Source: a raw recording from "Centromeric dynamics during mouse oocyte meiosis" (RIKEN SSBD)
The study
The archive holds confocal time-lapses of mouse oocytes in meiosis, covering SUMO, PIAS ligases, Sgo2 and PP2A at centromeres, and centromeric cohesion.

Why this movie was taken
It is one of several recordings of a two-colour kinetochore fusion, mEGFP-Rec8 fragment-mCherry-CENP-C. Some oocytes carry a fragment that is, by its name, cleavable; this one carries the version named non-cleavable (nc; "mut" in the file name), presumably as the control. Rec8 is the meiotic cohesin subunit cut by separase; CENP-C places the fusion at kinetochores. Left panel: fluorescence, mEGFP green and mCherry magenta, overlap white; both are probably on the fusion, since the archive's colour key seems copied from another set. Right panel: transmitted light, middle plane. The fluorescence is a maximum projection of only 5 planes 3.9 µm apart, so spots between planes may be dim or missed. 270 frames about 2.01 min apart, 0 to 539.9 min; field 35 µm, 0.138 µm per pixel. The meiotic stage at the start is not recorded. Whole-field jumps are probably microscope re-centring. One frame is missing and black. Images are smoothed, contrast is fixed for this movie, and bleaching is uncorrected.

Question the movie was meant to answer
How do the green and magenta signals at kinetochores compare over time when the Rec8 fragment is the version named non-cleavable?

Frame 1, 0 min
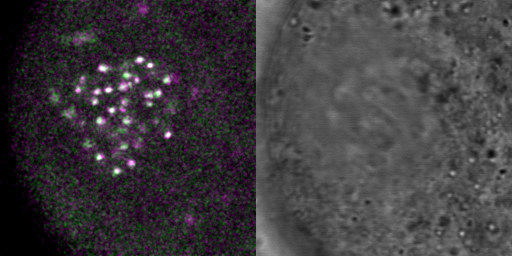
Separase activity at the kinetochores of a mouse oocyte is what this fusion is built to report. Rec8 cohesin holds homologous chromosomes together as bivalents through their arms, and sister chromatids together at their centromeres. From other work, separase cuts arm Rec8 at anaphase I, while Sgo2 and PP2A protect centromeric Rec8 until meiosis II. CENP-C anchors the fusion, so cutting a cleavable Rec8 fragment should free mEGFP and leave mCherry behind. The version here, named non-cleavable, should keep both tags together through anaphase, so any mEGFP loss would have to come from bleaching, turnover or focus.

Both tags now sit on the same kinetochores at about equal display brightness, as expected of an intact fusion. The two channels show no overall shift, so small offsets between tags within single spots probably reflect movement or noise rather than separation.

The kinetochores, about 33 resolved of the 40 expected on 20 bivalents (sister pairs counted once), cover a region about 16 µm across near the cortex, with no separated sets and no plate seen edge-on. The chromosomes form faint threads in a granule-poor zone with no clear nuclear envelope or nucleolus. This fits meiosis I after nuclear envelope breakdown, with separase presumably still inhibited. Prometaphase I cannot be told from a metaphase I plate viewed along the spindle, because the spindle is unlabelled.

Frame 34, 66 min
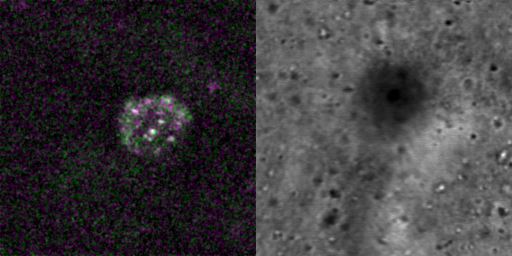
The oocyte goes through anaphase I and begins extruding its polar body, and the fusion keeps both tags. Until 44 min the bivalents stay spread over about 15 µm. At 46 min they part: roughly 15 kinetochores stay together near the cortex, while six or seven stand apart on the inner side, about 11 µm away centre to centre. By 48 min only one set remains in view, its partner probably beyond the imaged depth. At 50 to 54 min a rounded bulge pinched by a furrow stands out from the oocyte, as expected of a forming polar body. The visible set overlaps its neck in projection, so depth leaves open which side of the furrow it lies on.

The set then packs from about 11 to 12 µm across into a disc of about 10 by 8 µm by 60 to 66 min, with about 20 kinetochores resolved. That suits one dyad per homologue pair, each with paired sister kinetochores.

Through the split and packing, mEGFP stays about equal to mCherry, where separase must have been active to release the homologues. In two oocytes recorded with the cleavable fragment, mEGFP falls to roughly a third and a half of mCherry around the same transition, and in a third it dips only slightly. Both tags dim together here at 62 to 66 min, which points to depth or focus rather than selective mEGFP release.

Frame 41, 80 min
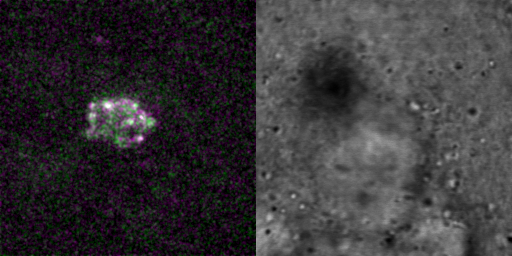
The kinetochores belong to one segregated set in late anaphase or telophase I, following the split at 46 min. At 68 to 70 min they stand out as roughly 20 bright spots in a rounded disc about 10 by 8 µm. That suits 20 dyads with paired sister centromeres, although planes may be missed. From 76 to 80 min the disc narrows to about 9 or 10 by 7 µm with crowded kinetochores, as if it is tilting toward edge-on, packing together, or both. A large rounded outline lies beside the set at 72 to 76 min, out of focus, and is probably the polar body as the oocyte turns. The partner kinetochores are not in view.

The two tags brighten together after 66 min, so that earlier dimming was mostly depth or focus rather than lost fusion. mEGFP still marks the mCherry-bright kinetochores at 80 min, as expected of an uncut fragment. A weak haze between spots, slightly richer in mEGFP, stays within the chromosome mass and is probably blurred kinetochores. Cytoplasmic mCherry-only specks change position between frames and are probably aggregates or lysosomal mCherry, not kinetochores that lost mEGFP.

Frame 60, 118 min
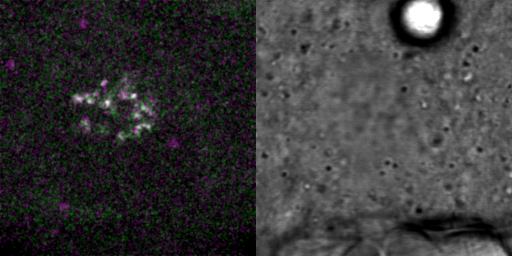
The segregated dyads stay packed through telophase and a brief interkinesis, then open out, probably as the meiosis II spindle assembles in prometaphase II. The kinetochores form a cap about 8 to 9 by 6 µm through 106 min, then spread to about 9 or 10 by 7 µm by 112 min and 11 by 8 µm by 118 min, around a kinetochore-poor centre. The timing is reasonable: in other mouse oocytes anaphase onset to interkinesis takes about 40 min, interkinesis about another 40 min, and individual chromosomes then separate out in prometaphase II [PMC6680117]. Here the opening begins about 65 min after the homologues parted. A membrane outline comes into view beside the oocyte's cytoplasm by 110 to 118 min, probably the boundary with the polar body.

mEGFP and mCherry brighten together around 92 to 106 min, then dim together while overlapping. An oil-like droplet, probably from microinjection, changes focus over the same period, so depth probably contributes. The mEGFP to mCherry balance stays near its starting value, so the kinetochores show no selective mEGFP loss after anaphase I.

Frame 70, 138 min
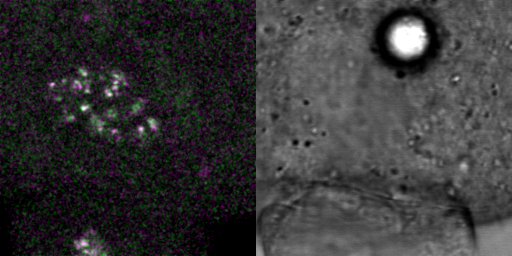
The oocyte's own chromosomes are now probably dyads in prometaphase II, and the first polar body carries the partner set. At 134 min, and clearly by 138 min, a few kinetochores at the edge of a second set come into view inside the rounded body against the cortex, about 20 µm from the oocyte's set. Field drift or rolling of the oocyte exposed them, rather than the cell forming the polar body now, and the rest of the set still lies outside the field.

The oocyte's kinetochores spread from about 12 µm at 124 to 126 min to 15 by 8 µm by 132 to 138 min. Probably a meiosis II spindle is pulling the dyads apart.

Both sets still carry mEGFP with mCherry. Since separase must have acted to separate the homologues, this supports the fusion being uncut, though a small mEGFP loss could go unnoticed.

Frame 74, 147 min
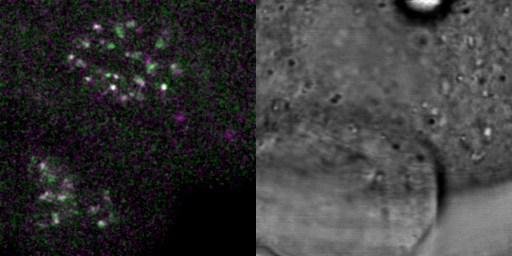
The first polar body's chromosomes are dispersed rather than packed. By 147 min its kinetochores spread over about 12 by 10 µm, in a larger and a smaller group. Drift brought more of them into view, but the set also shifts relative to the oocyte's droplet, so cell rotation or real dispersal within the polar body may contribute. Having about 17 resolvable spots there supports the reading that this is the segregated partner set.

The oocyte's roughly 20 to 25 visible spots remain scattered over about 15 by 11 µm without a plate. They rearrange every two minutes, as dyads would in prometaphase II while sorting out their microtubule attachments.

Both sets keep mEGFP with mCherry, and their balance is closely similar. Individual spots lean toward one tag or the other from frame to frame, but neither set shows a consistent loss of mEGFP, so the fusion still looks uncut after anaphase I in both cells. The mCherry-only specks between the sets lie in cytoplasm and are probably not kinetochores.

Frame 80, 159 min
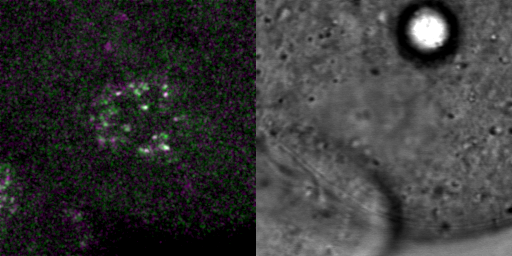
The oocyte's dyads are drawing closer together, probably as a meiosis II spindle begins to organise them in prometaphase II. Their kinetochores span about 14 to 15 µm until 155 min, then pull in to about 12 by 10.5 µm by 159 min. Most now lie in an open, ring-like arc around a centre holding only a few spots. That arrangement could be a belt forming around the spindle or an early plate seen nearly face-on. Tilt of the set could also shorten its outline, so true congression is not yet established.

The set also comes about 3 µm nearer the cortex relative to the droplet, while the polar body shifts sideways. This suggests that the oocyte and polar body are turning relative to each other. The polar body's kinetochores mostly leave the field, so their apparent loss is not degradation.

Most oocyte kinetochores still carry both tags. A few look greener or more magenta, but these differences fluctuate between frames, with no sustained mEGFP loss to suggest cleavage.

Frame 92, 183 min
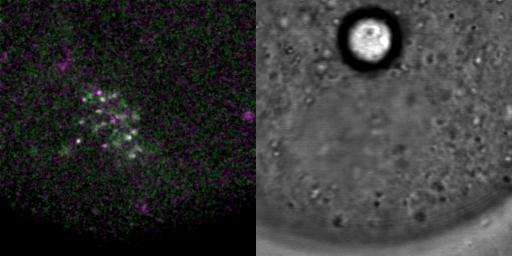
The dyads have most likely been organised around a meiosis II spindle, at the end of prometaphase II or in an early metaphase II plate. Their kinetochores close the open arc into a nearly complete ring, about 12 by 10 µm, at 163 to 167 min. The set then shortens, and by 183 min it is a slanted band about 11 by 6 µm crossing the granule-poor zone where the spindle should lie.

The band appears about 70 min after the dyads began to open out, close to the 70 min, give or take 20, that congression takes in other mouse eggs. There, metaphase II centromeres lie up to about 2 µm from the equator and up to about 4.6 µm from the spindle axis [PMC6680117], so a loose plate seen nearly edge-on is a fair reading. Much of the narrowing may still be rotation, turning a belt seen face-on toward edge-on: the polar body's edge retreats much farther than the droplet between 159 and 175 min, as if the oocyte is rolling. One or two kinetochores lie about 4 to 5 µm to one side from 175 to 183 min, perhaps dyads not yet aligned.

Individual kinetochores lean toward mEGFP or mCherry, but the set shows no sustained mEGFP loss, so the fusion still appears uncut.

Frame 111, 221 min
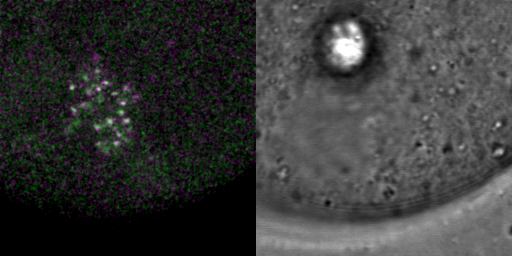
The dyads do not keep the narrow outline of 183 min, either because the plate loosens again or because it is now seen more face-on. Their kinetochores stay in a slanted band at 189 min, then broaden until they span about 12 by 12 µm by 209 min. By 221 min they are a group about 10 by 13 µm. The long dimension hardly changes while the short one does, which suits a disc turning as the oocyte rolls, and the droplet changes focus too. Dyads spreading along the spindle would also widen it, so prometaphase II and an unsteady metaphase II both remain possible.

At 209 min a short file of kinetochores lies 2 to 3 µm from the main group, and by 221 min the gap is mostly closed, consistent with a few dyads still adjusting their attachments. No two opposing sets form, so there is no sign of anaphase II.

Most kinetochores still carry mEGFP with mCherry, so the fusion appears intact. With no anaphase here, this interval adds no new test of cleavage.

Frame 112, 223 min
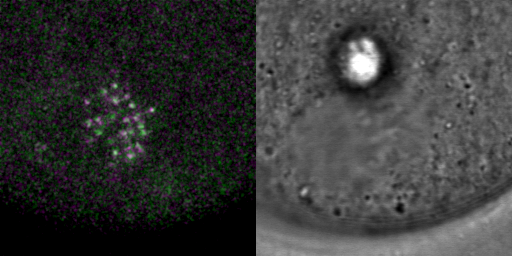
The dyads keep a loose, rounded array, which could be prometaphase II or a metaphase II plate seen obliquely, and they do not separate into two sets. The droplet, cortex and kinetochores all shift by about 3 µm together, so this is mainly the field moving rather than chromosome transport. After allowing for that, the set looks somewhat shorter, about 10 by 10 µm instead of 10 by 13 µm. Part of that comes from losing sight of a faint mCherry-rich spot at one end, and the rest is only about 1 µm, too little to call congression. Faint streaks in the transmitted light lie beside the kinetochores, probably chromosome arms.

Roughly 25 kinetochores are resolvable, and most carry both tags. A few lean toward mEGFP or mCherry, as in earlier frames, with no set-wide mEGFP loss. A weak, two-tagged patch about 6 µm from the group could be an unaligned dyad or background, and one frame cannot tell which.

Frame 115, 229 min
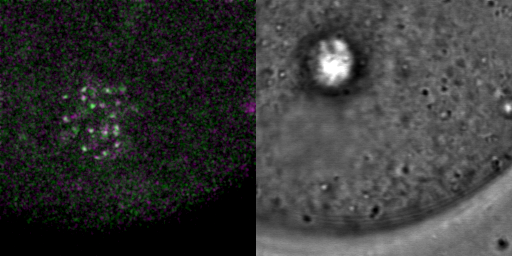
The dyads keep rearranging without splitting into two sets, in prometaphase II or an unsteady metaphase II seen obliquely. Their kinetochores occupy about 9 by 10 µm at both ends of the interval, spreading to nearly 11 µm at 227 min when a few lie to one side. Most of their 3 to 4 µm displacement is shared with the droplet, so it is mainly field motion. A pale rod about 3 µm long among the kinetochores at 227 min is probably a chromosome arm, lost at 229 min as depth or orientation changes.

Most visible kinetochores keep both tags. mEGFP leads mCherry across the set at 227 min, by about 40 per cent, and less so at 229 min, a fluctuation opposite to what cleavage would give. The fusion still looks intact, again without an anaphase to challenge it. The weak patch off the group recurs at 225 min but then fades, so its identity stays open. An mCherry-only speck entering view in the cytoplasm coincides with a refractile granule, supporting a lysosome or aggregate rather than a kinetochore stripped of mEGFP.

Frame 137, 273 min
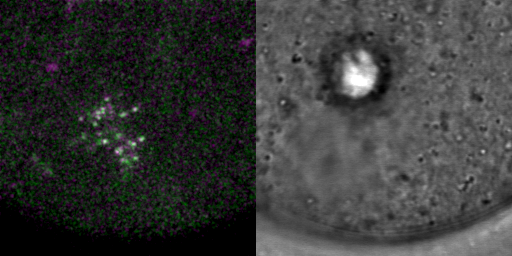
The dyads again present as a belt across the meiosis II spindle, possibly a metaphase II plate turned edge-on, but do not hold that outline. From a group about 9 by 10 µm, the kinetochores form a slanted band about 13 by 5 µm at 237 to 243 min. They broaden at 251 min, narrow again by 259 min, and lie over about 11 by 8 µm at 273 min, with a looser middle. This back-and-forth suits either a plate whose tilt changes, as the droplet's changing focus suggests, or dyads still adjusting their attachments. No two sets move apart, so anaphase II is not evident.

The weak patch about 7 µm from the group returns at 251 min and persists through 273 min, roughly keeping its place beside the band. It carries mEGFP and some mCherry, which makes an unaligned dyad, perhaps near a spindle pole, more likely than background.

mEGFP stays on most mCherry-marked kinetochores, with the balance fluctuating from spot to spot. The fusion still appears intact, but without a new anaphase this remains persistence rather than another cleavage test.

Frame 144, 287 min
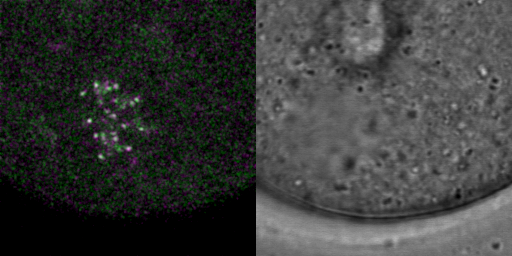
The dyads keep a loose array, either not yet settled on the meiosis II spindle or aligned on a plate now seen more face-on. Their kinetochores cover about 9 by 10 µm at first and reach roughly 10 by 11.5 µm at 283 min. At 287 min they still form upper and lower clumps bridged by scattered spots. The clumps do not draw apart steadily, so this is not anaphase II.

The set stays about 13 to 14 µm from the cortex while the droplet recedes from it, from about 8 to 12 µm away, and loses focus after 281 min. The droplet drifting or the oocyte rolling explains this better than spindle transport.

The off-set patch persists but looks blurred and drawn out, up to 4 µm long at 283 min, before fading as the focus changes. That weakens the single-dyad reading; several out-of-focus kinetochores or fusion at a spindle pole are also possible.

Most kinetochores still show both tags at 287 min. The tags are about equal at 275 to 277 min, and mEGFP is somewhat ahead from 279 to 285 min, so there is no mEGFP loss of the kind cleavage would give.

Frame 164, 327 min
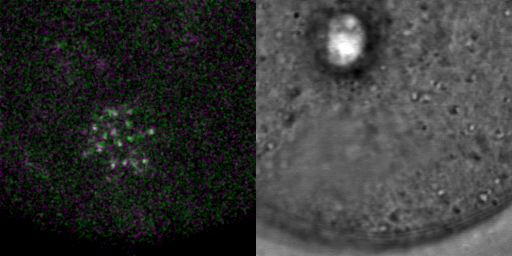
The dyads exchange positions within a loose array, in prometaphase II or in a metaphase II plate whose orientation keeps changing. Their kinetochores cover about 10 by 11 µm through 307 min. At 313 min, many form a ring about 6 µm across with a smaller clump beside it. By 321 min they are a slanted band, and at 327 min a loose group about 9.5 by 9 µm. The ring is too brief to be a stable belt. After 313 min the cortex blurs and the droplet sharpens, so depth contributes to these changing outlines. The set stays about 13 µm from the cortex, and nothing suggests anaphase II.

The off-set patch resolves into at least two small spots at 301 to 313 min, then fades. This favours one or more unaligned dyads over diffuse fusion at a spindle pole, though aggregates remain possible.

Several kinetochores are richer in mEGFP at 327 min, while mCherry is more evident at 321 min. This fluctuation is not mEGFP loss, so the fusion still appears uncut.

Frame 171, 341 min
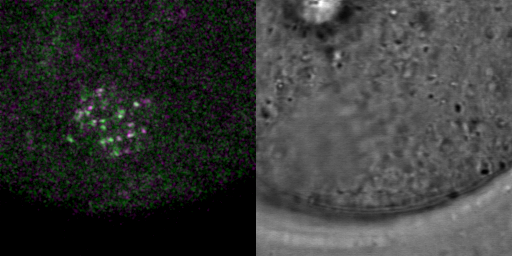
The dyads keep shifting within a loose array on the meiosis II spindle, with at least one not aligned. Their kinetochores change arrangement at each time point but still occupy a loose group, about 9 by 9 µm at first and about 10 by 9 µm at 341 min, leaving aside one outlier. That kinetochore lies 2 to 4 µm to one side from 337 min on, probably on a dyad not yet aligned. The rest could be in prometaphase II or on a plate seen away from edge-on. No two sets form, so anaphase II is still not evident.

The set comes roughly 2 µm nearer the cortex, mostly after 333 min, while the droplet recedes from it. This is within earlier variation, so oocyte rolling or a depth change is as likely as spindle movement.

The faint off-set patch returns at 333 and 339 min and weakens between, without resolving its identity.

mEGFP dominates at 333 min, mCherry is more evident at 339 min, and both are clear at 341 min. The fusion therefore still appears uncut, again without a new anaphase to test it.

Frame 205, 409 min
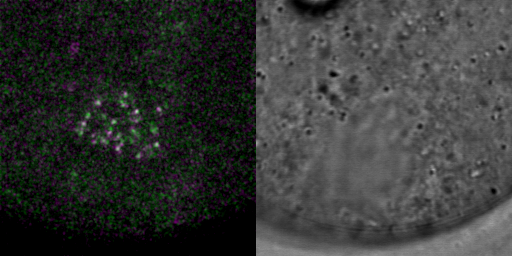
The dyads line up into what may be a metaphase II plate seen edge-on, then open out or turn so that the plate is seen more face-on. By 353 min their kinetochores form a slanted band about 12 by 6 µm, with short parallel files of spots at one end, as paired sister kinetochores on a plate would give. The band loosens by 363 min, opens toward a ring around a sparse centre by 387 to 397 min, and covers about 12 by 9 µm at 409 min. The droplet's changing focus means tilt contributes. No second set moves away, so anaphase II is still not evident.

The off-set patch recurs from 353 to 397 min, about 7 to 11 µm from the group on its cortical side, roughly perpendicular to the slanted band. With several faint spots at 375 and 387 min, it could be unaligned dyads near a spindle pole or fusion aggregates there. It nearly vanishes by 409 min.

mEGFP still accompanies mCherry on most kinetochores, without set-wide mEGFP loss. The fusion therefore still appears uncut, but no new anaphase tests it.

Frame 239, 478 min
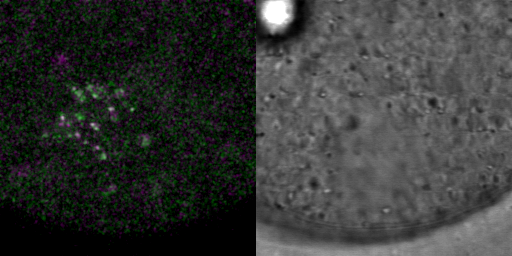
The dyads line up again, best at 456 min, without keeping that outline, in an unsteady or turning metaphase II plate or a prolonged prometaphase II. Their kinetochores form a slanted band at 421 min, then by 432 min a broader array about 11 by 9 µm with spots in short files. At 456 min they form a band about 11 by 7.5 µm with closely spaced parallel files, perhaps sister kinetochores on partly aligned dyads. The band breaks into a branched group by 466 min and a loose set about 12 by 10 µm at 478 min. Scattered spots still bridge its inner cluster and cortical file, so this is not convincing anaphase II. The droplet's strong focus change makes depth a likely contributor, including to the dimmer spots.

The cortical patch recurs, and a second faint patch appears about 11 µm from the group on its inner side from 444 to 466 min. The two are not squarely opposite across the band, which weakens the spindle-pole reading; unaligned dyads or aggregates fit too.

mEGFP still accompanies mCherry, and is slightly ahead over the interval as a whole, opposite to the loss expected from cleavage.

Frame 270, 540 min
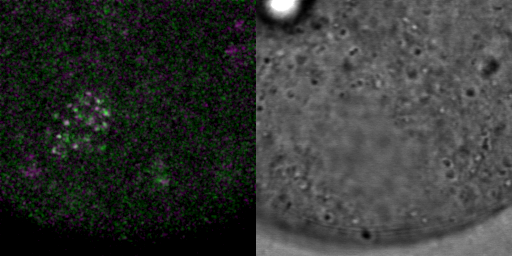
The dyads probably line up across the meiosis II spindle again, more clearly than in most of the earlier intervals, which fits a metaphase II plate seen nearly edge-on. Their kinetochores stay in a loose group through 510 min, become a slanted band by 520 min, stretch to about 14 by 5 µm at 530 min, and shorten to about 10 by 6 µm at 540 min. No second set moves apart. From other work, unfertilised mouse eggs arrest at metaphase II, so anaphase II would not be expected.

The cortical patch stays 12 to 13 µm from the group from 498 min, nearly perpendicular to the band. At 530 min the granule-poor zone extends to both sides of the band, with the patch toward its cortical end. This restores the spindle-pole reading I weakened at 478 min, though unaligned dyads there remain possible.

Most kinetochores end with mEGFP and mCherry together. mEGFP is now slightly ahead of mCherry compared with the start, perhaps because mCherry bleaches or turns over faster. The mCherry-only blob beside the band matches a dark granule at 520 to 530 min, so is probably not a stripped kinetochore. The fusion appears uncut, resting on the anaphase I at 46 min.

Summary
In oocyte meiosis, separase cuts Rec8 cohesin on chromosome arms so homologues part, while Sgo2 and PP2A are known to protect centromeric Rec8 until meiosis II. Here CENP-C holds a Rec8 fragment at kinetochores, with mEGFP on the end that cleavage should free and mCherry on the end that stays.

At 0 min about 33 kinetochores are spread over 16 µm in a granule-poor zone, in meiosis I before anaphase. At 46 min they part into two groups, and at 50 to 54 min a furrowed bulge shows the polar body being extruded. One segregated set then packs into a disc of about 20 kinetochores (60 to 80 min), stays compact through a brief interkinesis, and opens out from about 110 min. The partner set is seen in the polar body at 134 to 157 min.

The oocyte's dyads form a first narrow band at 183 to 187 min, about when congression should finish (70 min, give or take 20, in other mouse eggs [PMC6680117]). For the next 350 min the array stays about 11 to 13 µm long while its width varies, from narrow bands (237 to 243, 353, 520 to 540 min) to loose groups and rings. It never splits into two sets. This suits a metaphase II plate turning as the oocyte rolls, an unsteady plate, or a long prometaphase II; the movie does not separate these.

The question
MEGFP and mCherry stay together on most kinetochores throughout, as expected if separase cannot cut this fragment. Their display-brightness ratio averages 1.01 before anaphase, 1.03 from 46 to 80 min and 0.98 from 82 to 118 min, so anaphase I brings no mEGFP dip. The polar body's set keeps both tags as well. Each signal falls to about half by the end, probably from bleaching, turnover and depth, and the ratio drifts up to about 1.14, opposite to cleavage, perhaps because mCherry fades faster.

Oocytes of the same set with the cleavable fragment show what cutting looks like: around anaphase I the ratio falls to about 0.35 in one, 0.53 in a second and only 0.85 in a third, and in the first two it largely recovers over roughly 40 to 60 min, probably as uncut fusion replaces cut fusion. Two other non-cleavable oocytes show no comparable dip around their packing or division.

So the movie answers its question for anaphase I. The ratios come from smoothed, display-scaled images in which the brightest early spots saturate, so a small loss could be missed, and no anaphase II tested the fusion again.

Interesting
1. The dyads line up repeatedly without keeping a narrow outline. A plate that changes tilt explains the steady length, but a few dyads beside the group (203 to 209 and 337 to 341 min) suggest some unstable attachments. A similarly broad array in a cleavable oocyte argues against an effect specific to the uncut fragment, though the fusion itself or imaging could still matter. I am moderately sure of the behaviour, less of the cause. Full-depth imaging of DNA and tubulin, with uninjected and low-dose controls and a cold-stable microtubule assay, would test this.

2. A faint two-tagged patch recurs beside the set, on its cortical side late in the movie (353 to 397 and 498 to 540 min). It could be unaligned dyads near a spindle pole, fusion collecting at the pole, or polar body kinetochores blurred from another depth. Its recurrence is fairly sure, its identity is not. DNA, pericentrin and endogenous kinetochore labels would separate these.

3. The polar body's kinetochores keep the fusion and occupy about 12 by 10 µm at 147 min, so its chromosomes stay dispersed, perhaps on microtubules. Drift exposed the set only briefly here, but two cleavable oocytes also show scattered polar body kinetochores for hours, so I am moderately sure. A larger field with DNA and tubulin labels would show what moves them.

